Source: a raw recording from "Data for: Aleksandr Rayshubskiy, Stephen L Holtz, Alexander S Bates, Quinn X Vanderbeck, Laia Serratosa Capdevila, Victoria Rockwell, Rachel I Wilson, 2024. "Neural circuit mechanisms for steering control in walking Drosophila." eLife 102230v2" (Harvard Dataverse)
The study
The paper concerns the neural circuits that control steering in walking Drosophila. This part of the deposit is volumetric two-photon imaging of the central complex: 177 trials of 60.5 s, from four experimental and four control flies.

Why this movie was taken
It is one trial of many, from experimental fly 19, not chosen for its content. From file labels (inferred), E-PG compass neurons express the calcium indicator GCaMP6f and P-EN1 neurons carry the ATP-gated channel P2X2, so that pump puffs, presumably of ATP, would activate P-EN1; controls lack the P-EN1 driver. Top: green is channel 1 (inferred GCaMP6f), magenta the red detector (source unknown). Bottom: green dF/F of the same field, black-red-yellow-white for 0 to 2.2, relative to each pixel's 20th percentile. Inferred puffs at 2.7, 11.4 and 41.0 s, from an unlabelled rig channel. 250 frames, 0.2421 s each, 0 to 60.5 s. Each frame averages 3 volumes of 16 planes (nominal step 5 µm), so depths overlap. Smoothed; no motion correction, so brain movement can also change dF/F. The neuropil is not named (possibly the ellipsoid body seen obliquely) and may extend out of the field; orientation and scale are unknown. Walking is not shown.

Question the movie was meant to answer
Where and when does the green signal change during the trial, and do any changes bear a relation to the puffs?

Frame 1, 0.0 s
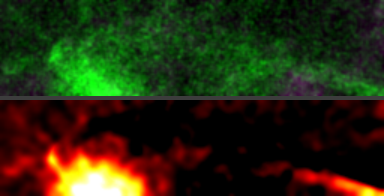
E-PG neurons are the fly's compass cells. From other work, their dendrites tile the ring-shaped ellipsoid body, their axons run to the protocerebral bridge and gall, and recurrent excitation with broad inhibition confines activity to one "bump" whose position follows heading. P-EN neurons receive E-PG output in the bridge and return excitation to the ellipsoid body shifted by about one sector, so turn signals carried on one side push the bump round. Here P-EN1 cells presumably carry P2X2, so an ATP puff should depolarise them and, through them, shift or reshape E-PG activity, creating a mismatch between the compass and the fly's intended direction.

Before any inferred puff, the first being due at 2.7 s, E-PG calcium is already concentrated in one part of the neuropil: GCaMP6f there reaches the top of the dF/F range, while the tissue between it and the opposite flank sits near baseline. This fits a standing compass bump, held by the network itself. A thinner strip on that opposite flank is also raised, perhaps the bump's other edge, a separate process, or brain movement. The active region is cut off by the field's edge, and depths overlap, so I cannot assign it a heading.

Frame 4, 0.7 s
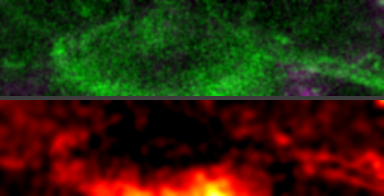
The E-PG bump is relocating on its own, about two seconds before the first inferred puff. Calcium falls on the flank that held the bump, from the top of the dF/F range to a modest elevation. Activity spreads along the cut-off edge of the neuropil by 0.5 s, then a second focus rises toward the opposite flank, and by 0.7 s it is the stronger of the two. The brain settles from a displaced position within the first 0.2 s, but most of the relocation comes afterwards, while it lies still, so displacement is a poor explanation.

This is what a natural turn would produce: P-EN input, carrying turn signals, excites neighbouring E-PG sectors while broad inhibition silences the old ones. Walking is not shown, so the turn is a guess. The edge between the flanks is itself active at 0.5–0.7 s, which suits a bump sliding round through the partly hidden sectors better than a jump, although fading GCaMP6f signal could add to the two-sided pattern.

The thin strip beyond the neuropil resolves into two strands, its form when the brain is at rest, so it is probably a separate process, not the bump's edge.

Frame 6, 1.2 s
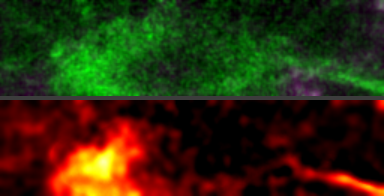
E-PG signal swings back to the flank that held it at the start, still about 1.5 s before the first inferred puff, so that puff cannot explain it. At 1.0 s the two foci along the cut-off edge are about equal, the newer one having weakened. By 1.2 s GCaMP6f on the original flank nears the top of the dF/F range and extends inward, up toward the arc, while the edge and the other focus fall close to baseline.

A rapid return turn could move the bump this way, with P-EN input exciting the regained sectors and inhibition silencing the losing ones, though walking is not shown. The brain shifts only slightly at 1.2 s, far less than at the start, and the handover remains when that shift is removed. Displacement may sharpen the last step and make the thin process look single again, but it does not create the change. Two reversals within about a second show that this compass can move quickly without any logged stimulation.

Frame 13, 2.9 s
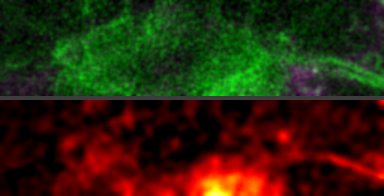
The E-PG bump first strengthens on its original flank, then activity passes to the opposite flank, and that handover starts before the first inferred puff. At 1.5 s GCaMP6f saturates the dF/F range along much of the original flank while the other side is near baseline, a single bump with strong local excitation and probably broad inhibition elsewhere. It is shrinking by 1.9 s, and by 2.4 s a comparable second focus has risen. The old focus fades over about a second, as expected if drive ceased and calcium then decayed. The tissue between them stays low, so the bump either jumped or travelled through the cut-off part.

Both foci are weak at 2.7 s, then the newer one brightens sharply by 2.9 s. P-EN1 activation could have boosted it, but a similar spontaneous shift occurred before any puff.

The neighbouring process had already split into two strands by 1.9 s while the old bump remained strong, so displacement alone cannot explain the handover.

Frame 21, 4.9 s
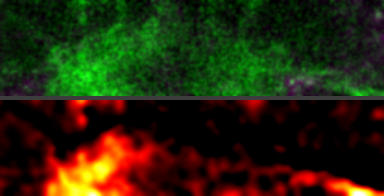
The E-PG network answers the first inferred puff with a burst along the cut-off edge, between the flanks and toward the newer one, then returns to its original flank. From a weak state at 2.7 s, activity in the strongest sector climbs more than threefold, to a dF/F of about 2.7 at 3.4 s, higher than anything earlier in the trial. The brain is still during this rise, so calcium really increased.

P-EN1 cells depolarised through P2X2 could drive this, since P-EN activation reliably raises E-PG calcium in other work (PMC5440168). The handover to this flank had begun by 2.4 s, so the puff did not start it, but the renewed, larger rise after 2.7 s is a good candidate for an evoked response. One event cannot prove it.

The bump then holds beside the edge until about 4.4 s, weakens, and by 4.9 s sits on the original flank, while the tissue between stays low. A natural turn or the network's relaxation after the drive could bring it back. The brain is displaced at 3.6–3.9 s and again at 4.9 s, yet the bump is on opposite flanks, so displacement does not set its side.

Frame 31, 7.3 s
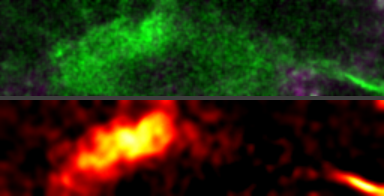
The E-PG bump consolidates on its original flank, then moves along the neuropil's visible arc toward the middle. GCaMP6f saturates the dF/F range near the cut-off edge by 5.6 s, and by 6.1 s activity reaches further up the arc while the opposite flank stays near baseline. This extension retreats from 6.3 s, but by 7.3 s the arc carries the strongest signal and the old focus at the edge has dimmed.

The retreat starts while the brain lies almost still, so the bump itself probably wavered; displacement at 6.6–6.8 s then exaggerates it. The brain is only slightly displaced at 6.1 and 7.3 s, yet the bump differs, so it has probably moved. Neighbouring sectors being recruited as the old ones fall silent suits P-EN input during a turn, though walking is not shown.

This part of the arc can clearly carry E-PG activity, so its silence during earlier handovers was not missing reporter. The shift comes over 4 s after the inferred puff and before the next, so no link is evident.

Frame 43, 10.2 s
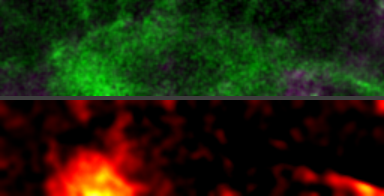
The E-PG bump dwells on the arc for about two seconds, then slides back down to the original flank by the cut-off edge, all before the 11.4 s puff. From 7.3 to 9.4 s GCaMP6f stays high on the arc, alternating between a compact focus and a band stretched toward the edge (7.8 and 8.7–9.0 s), while the opposite flank stays near baseline. Recurrent excitation probably holds the bump there. The brain is nearly still when the band stretches at 8.7 s, so neighbouring sectors are probably recruited for a moment.

The return takes about 0.7 s. The top of the arc weakens first at 9.7 s, the flank below it leads by 9.9 s, and by 10.2 s the focus at the edge dominates while the arc has almost emptied. This ordered passage through neighbouring sectors suits P-EN turn input moving the bump step by step, rather than a jump. The brain is displaced at 9.7 s, which may blur the steps, but the sequence remains when that shift is removed. With the 2.7 s puff 7 s past, this looks spontaneous.

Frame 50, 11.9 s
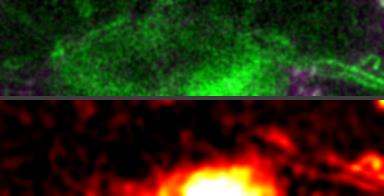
The E-PG bump holds on its original flank for over a second, then bursts along the cut-off edge and onto the opposite flank straight after the 11.4 s inferred puff. GCaMP6f on the original flank is high through 11.4 s. By 11.7 s it has halved, while activity rises along the edge toward the other flank, and by 11.9 s that region saturates the dF/F range and the old sectors are near baseline. Activity in the strongest sector more than doubles, from a dF/F of about 1.4 to 3.4, the highest so far.

The timing, place and strength repeat what followed the first puff, when the edge also brightened within about 0.7 s. This is how P-EN1 cells depolarised through P2X2 could act: they excite the E-PG sectors they target, and broad inhibition silences the old bump. Such a forced shift would put the compass out of register with the fly's true heading. The earlier passage along the edge at 0.5–0.7 s, before any logged puff, shows that the network can also reach these sectors unaided, though more weakly.

The neighbouring process resolves into two strands because the brain is returning to rest. A small loop on it also brightens by 11.9 s, probably an E-PG neurite belonging to the newly active sectors.

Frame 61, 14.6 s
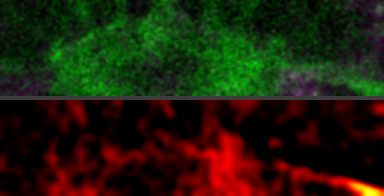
The E-PG response to the second inferred puff decays over about two seconds as the bump moves off the cut-off edge and up the flank nearest the neighbouring process. GCaMP6f saturates the dF/F range by the edge until 12.9 s, with its highest point near 12.2 s. The edge itself loses half its signal by 12.9 s, while sectors further up the flank gain, and by 13.4–13.6 s the bump is centred on the flank. By 14.1 s only weak signal remains, shared with the original flank, and at 14.6 s a low, diffuse patch still favours the newer flank.

A brief P-EN1 drive that ends, followed by calcium clearance and reporter decay, would give this time course, and the network's own excitation probably then decides where the bump settles. The response to the first puff also faded within about two seconds.

The brain is displaced at 12.9 s and less so at 14.1–14.6 s, but the fall in activity remains when those shifts are removed, so the weak state is probably real. Low drive, as in quiet flies, could explain it, or the bump may partly occupy unseen sectors.

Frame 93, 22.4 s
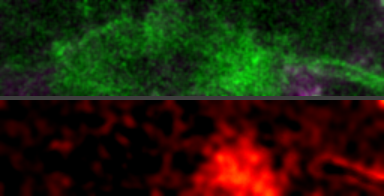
The E-PG bump re-forms on the flank nearest the neighbouring process, where the response to the 11.4 s puff settled, and keeps that position for over six seconds while its strength rises and falls. GCaMP6f is high again by 15.6 s, while the original flank stays low, as expected of recurrent excitation favouring one position against broad inhibition. A steady heading or a standing fly would suit this, but walking is not shown.

Bump amplitude varies far more than position. It declines from 16.9 s, with faint activity on the arc, and is weak at 17.9–18.2 s, then surges within half a second to its peak at 18.7 s and is lower again at 22.4 s. The brain is still through this decline and surge, so they are probably real changes in E-PG drive. At 19.7 s, however, the neuropil is displaced, so the lower signal there is less certain.

The bump therefore fades and returns at one place without any puff. Activity here is well below the burst after the puff, and persistence so long after a brief stimulus more likely reflects the network itself or its sensory input.

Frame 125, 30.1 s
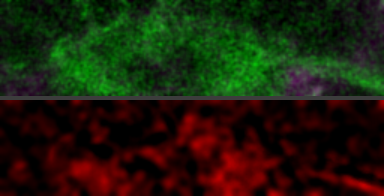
The E-PG bump ends its long dwell on the flank nearest the neighbouring process, losing most of its strength after two peaks, with one brief full return. GCaMP6f there is highest at 24.1–24.3 s and again at 25.3 s, with the original flank near baseline. By 26.2 s only weak, diffuse activity remains, reaching toward the arc. After two seconds of this, a compact bump flares on the same flank at 28.2 s, then by 28.9 s it weakens and spreads up the flank onto the arc. By 30.1 s weak signal is spread over both flanks and the arc, with no clear winner.

The brain moves very little in this interval, so the losses and the flare are real changes in activity.

Recurrent excitation has probably weakened, perhaps with reduced locomotor drive, and a short input at 28.2 s could briefly restore it. A bump moving quickly or into the unseen part would also look faint. The spread onto the arc at 28.9 s could be the start of such a move. The last puff was over 14 s before 26.2 s, so this looks spontaneous.

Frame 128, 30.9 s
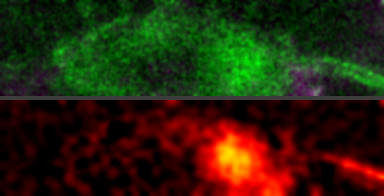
The E-PG network snaps back into a single bump on the flank nearest the neighbouring process, the one it held during the long dwell. Between 30.1 and 30.4 s, GCaMP6f there nearly triples, from weak signal to about two thirds of the dF/F range, while the original flank loses its share of the diffuse signal. A small rise in local drive, from sensory input or walking, could do this if recurrent excitation amplifies one group of sectors and broad inhibition silences the rest. The rise in one frame is within GCaMP6f's speed.

The brain is almost still from 30.1 to 30.9 s, so displacement explains neither the return nor the slight dip at 30.6 s; both are probably changes in activity. By 30.9 s the bump is strong again.

The weak state at 30.1 s was therefore a short lull, and re-forming on this flank suggests its position was retained or restored by input. The last puff was 19 s earlier, so this looks spontaneous.

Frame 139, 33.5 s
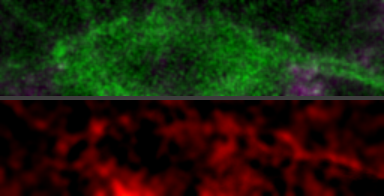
The E-PG bump holds for about a second on the flank nearest the neighbouring process, then falters there. GCaMP6f stays high through 31.8 s, and by 32.1 s the peak is lower and sits closer to the cut-off edge. It drops to weak, patchy signal at 32.6 s, recovers partly by 32.8–33.0 s, and by 33.3–33.5 s is nearly gone, while a modest focus appears on the original flank at the edge.

The partial recovery suggests recurrent excitation was near failing, with old and new positions then competing; fading drive or a turn could tip the balance. The new focus is too weak to call a completed handover.

The neighbouring process changes its look during this flicker, but the brain moves only slightly, much less than in earlier displaced episodes. Displacement alone is therefore a poor explanation, and the flicker is probably a real instability of the bump. With the last puff over 20 s past, this looks spontaneous.

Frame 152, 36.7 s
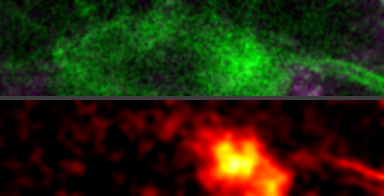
The E-PG network recovers its bump on the flank nearest the neighbouring process, loses it again almost completely, and then restores it at high strength. By 34.0 s GCaMP6f there is moderate again and the brief focus on the original flank has gone, so the competition at 33.5 s ended without a handover.

The bump stays moderate to 34.7 s, then fades, and at 35.2–35.5 s the flank is nearly silent, with only faint activity on the arc. It re-forms by 35.7–36.0 s, reaches up toward the arc at 36.2 s, and by 36.7 s is compact and strong, with the original flank near baseline. A rise in shared drive, perhaps as the fly began walking, could let recurrent excitation amplify the sectors already favoured.

The brain is displaced at 35.0–35.2 s and may deepen that lapse, but the flank is still weak at 35.5 s, when the brain is almost back, so the lapse is probably real. The brain is still at 36.2 and 36.7 s, so the final surge is too. It comes 25 s after the last puff and over 4 s before the next, so it looks spontaneous.

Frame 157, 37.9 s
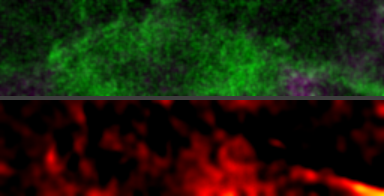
The E-PG bump holds near full strength on the flank nearest the neighbouring process until about 37.2 s, then fades in place over roughly 0.7 s without handing over to another position. GCaMP6f has narrowed to a small peak by 37.4 s, and by 37.9 s only weak, patchy signal remains near the cut-off edge, with a trace on the original flank too faint to count as a new bump. A stepwise fade like this suits loss of drive followed by calcium clearance and reporter decay. Recurrent excitation alone apparently did not sustain the surge, perhaps because a brief input, such as a walking bout, ended.

The process is still two-stranded at 37.4 s, when the bump has already weakened, so the early decline is probably real. By 37.7 s the process is single and bright and the neuropil looks displaced, so brain movement probably exaggerates the final loss. The next inferred puff is 3 s away, so this lull looks spontaneous and shows that the network's state was already fluctuating before that puff.

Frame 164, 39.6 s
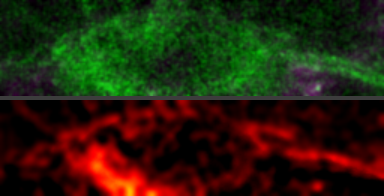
The E-PG bump leaves the flank nearest the neighbouring process and re-forms on the original flank, passing through competition and a network-wide lull. GCaMP6f first recovers to a moderate level on the old side at 38.1 s, so the fade at 37.9 s was not its end. By 38.4 s the two flanks are about equal. Neither wins: both are weak by 38.9 s and nearly silent at 39.1 s. A faint focus on the original flank at 39.4 s then surges within one frame to a strong band down to the cut-off edge, leaving the other side low.

Low drive probably let two positions coexist weakly, and a renewed input then let recurrent excitation and inhibition select one. A turn or passage through the unseen part is also possible.

Thin outlines along the neuropil suggest brain displacement at both 39.4 and 39.6 s, and the process looks similar in both, so the surge itself is probably real. It precedes the 41.0 s puff by over a second, so this handover is spontaneous.

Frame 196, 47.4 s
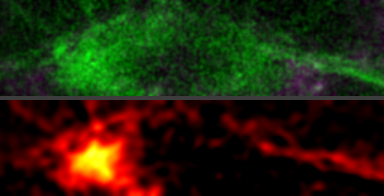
The E-PG network answers the third inferred puff with another burst at the cut-off edge, then returns to its original flank. Before it, the bump moves between that flank and the arc, leading up the arc at 40.8 s and near the edge of the flank at 41.3 s. By 41.5 s GCaMP6f at the edge saturates the dF/F range, and the strongest sector reaches about 3.1 at 41.8 s, from about 0.9 before the puff. Activity then spreads along the edge toward the opposite flank (42.0–42.5 s), retreats by 43.5 s, and the original flank holds the bump through 47.4 s.

The three puffs share a pattern: within a second, a brief burst centred on or beside the edge, stronger than any other activity after the first second of the trial. P-EN1 cells exciting a fixed group of E-PG sectors would explain it. The burst starts from the original flank here and stays nearer to it, so the prior bump position probably shapes the outcome.

The brain shifts from 41.5 s, bringing more of the lower neuropil into view, which exaggerates the spread. However, the burst peaks before the shift does and fades while it persists, and the loop on the neighbouring process brightens too. Displacement alone is therefore unlikely to explain it.

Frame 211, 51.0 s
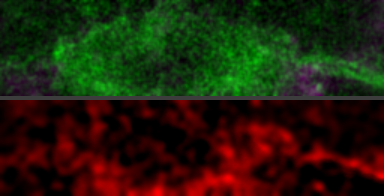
The E-PG bump holds the original flank for about three more seconds, with one lapse, then slides to the cut-off edge and dissolves toward the flank nearest the neighbouring process. At 48.1 s GCaMP6f is much reduced and concentrated at the edge. The bump is back at moderate strength by 48.6 s and strong from 49.3 to 50.5 s, so its position was probably retained through the lapse, perhaps by recurrent excitation. At 50.8 s the focus is weaker and lies at the edge, and by 51.0 s it has almost gone, leaving low signal along the edge and up the other flank, which is now the brighter one in the fluorescence itself.

This could be a handover through the partly hidden sectors caught midway, or a drop in drive that lets positions coexist. The brain sits slightly off its rest position at 48.1 and 51.0 s, but equally so when the bump is strong at 49.3 s, so displacement is a poor explanation for either loss. This passage along the edge, 10 s after the last puff, is far weaker than the bursts that followed the puffs, so spontaneous shifts use the same route without their surge.

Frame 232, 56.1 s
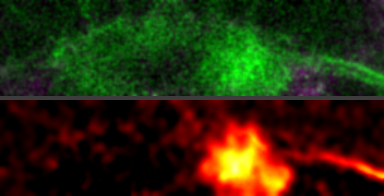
The E-PG network spends over four seconds in a low state without a lasting winner, then surges into one strong bump on the flank nearest the neighbouring process. GCaMP6f there is only weak to moderate from 52.0 to 54.4 s, peaking at 52.7 s, with faint activity on the arc that is as strong as the flank at 53.5 s. By 55.4 s that flank is near baseline and a weak focus lies on the original one, yet 0.7 s later the favoured flank nears the top of the dF/F range and the rest is almost silent.

The long lull supports lost drive over the midway handover I offered at 51.0 s. Renewed drive, perhaps from walking or a turn, probably let recurrent excitation and broad inhibition select one position.

The process and neuropil shift between 55.4 and 56.1 s, so displacement may sharpen the switch, but the raw fluorescence also rises strongly. At 15 s after the last puff, this looks spontaneous.

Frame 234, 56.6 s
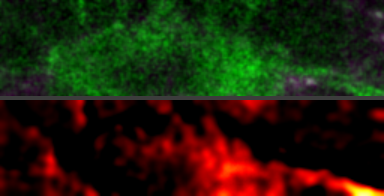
The E-PG bump that surged at 56.1 s fails to hold: it fades in place on the flank nearest the neighbouring process within about half a second, with no rival position winning. GCaMP6f near the top of the dF/F range shrinks to a small core by 56.4 s, and by 56.6 s only moderate, diffuse signal remains there, with weak activity reaching toward the arc. A brief input that ended, followed by calcium clearance and reporter decay, would give this stepwise loss, much like the fade at 37.9 s; recurrent excitation again seems too weak to sustain the bump alone.

The brain has clearly moved too, since the process shifts toward the cut-off edge and thin outlines appear along the original flank. The drop is probably exaggerated, although the raw fluorescence on the favoured flank also falls. My claim at 56.1 s that renewed drive had selected one position holds only briefly. No puff is near, so this looks spontaneous.

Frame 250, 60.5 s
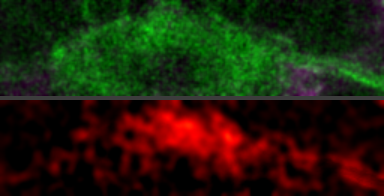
The E-PG bump flickers twice on the flank nearest the neighbouring process, then spreads along the visible arc toward the middle as the trial ends. GCaMP6f there is fairly high again at 57.3 s, so the fade at 56.6 s was a brief dip, probably deepened by displacement. It sinks to weak signal by 58.1–58.6 s, recovers by 59.3 s, reaches up the arc by 59.8 s, and by 60.5 s is broad, moderate and centred on the arc, with the flank near the edge emptied.

The brain is still from 58.6 s to the end, and the arc's raw fluorescence also rises, so the recovery and the spread are probably real. P-EN turn input recruiting neighbouring sectors could produce this, though walking is not shown.

This comes over 18 s after the last puff, so it looks spontaneous. Across the trial, E-PG activity shifts and fades repeatedly without puffs, but each of the three puffs is followed within a second by a burst at or beside the cut-off edge, to the highest levels the bump reaches after the trial's first second. Evoked and spontaneous changes are thus probably superimposed.

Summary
E-PG neurons form the fly's compass. In other work, recurrent excitation and broad inhibition hold their activity as one bump, which P-EN input shifts during turns. Here, GCaMP6f signal mostly formed one dominant focus in a neuropil cut off by the field's edge. It passed along the edge from one flank and back (0.0–1.2 s), and was moving again when the first inferred puff came. A burst at the edge followed (3.4 s), then a return to the original flank (4.9 s) and a slide up the arc and back (7.3–10.2 s). The second puff was followed by a larger burst (11.9–12.2 s), after which the bump favoured the flank nearest the neighbouring process until about 38 s, with many lulls (14.6, 18.2, 26.2, 30.1, 35.2 s). It re-formed on the original flank by 39.6 s, burst along the edge after the third puff (41.5–41.8 s), and returned there until about 50 s. A long weak state, a surge at 56.1 s and broad activity on the arc at 60.5 s ended the trial. Natural turns and changing drive could explain the spontaneous changes, but walking is not shown.

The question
The movie answers where and when, and supports a link to the puffs. E-PG signal changed on both flanks, the arc and the edge throughout, mostly without a puff. Yet all three puffs were followed within a second by a brief burst at or beside the cut-off edge. Corrected for brain movement, dF/F in the strongest sector rose from about 0.8 to 2.7, 1.4 to 3.6 and 0.9 to 3.1, the three largest such peaks in the trial. The brain was still for the first and nearly still for the second; it shifted during the third, but the burst peaked before the shift did. Single trials from two other experimental flies show bursts after all ten of their puffs, while two control trials show no time-locked response to 15 puffs. This fits P-EN1 exciting a set of E-PG sectors, as P-EN activation does in other work (PMC5440168). What remains open: the first handover had begun before its puff, similar weaker passages occurred without puffs (0.7, 51.0 s), and after the burst the bump stayed near the new side once and returned within about 2.5 s twice. P-EN1 activity and the substance puffed are inferred.

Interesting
1. E-PG activity often faded and recovered on the same flank (28.2, 30.1–30.9, 35.2–36.7 s), with little brain movement in most cases. Position may survive low amplitude, or sensory input may restore it. The recoveries are secure; stored position is a guess. Imaging the whole ring in darkness, with walking recorded, would test it.

2. Weak states were absent in the first 14 s and from about 39.6 to 50 s, and common at 26–39 s and after 51 s. Less walking or falling arousal could lower shared drive, or some sectors may simply give a weaker signal, since the bump was mostly near the process when weak. Overall baseline fluorescence hardly changed, so bleaching is a poor explanation. I am sure of the pattern, not the cause. Trials with matched walking and the complete ring would separate these.

3. After the puffs, the bump either settled near the new side (after 11.4 s) or went back (by 4.9 and 43.5 s). The forced position may persist only when it agrees with, or is not opposed by, sensory cues. I am unsure. Puffs delivered at known bump positions, with and without visual cues, would distinguish this from chance.

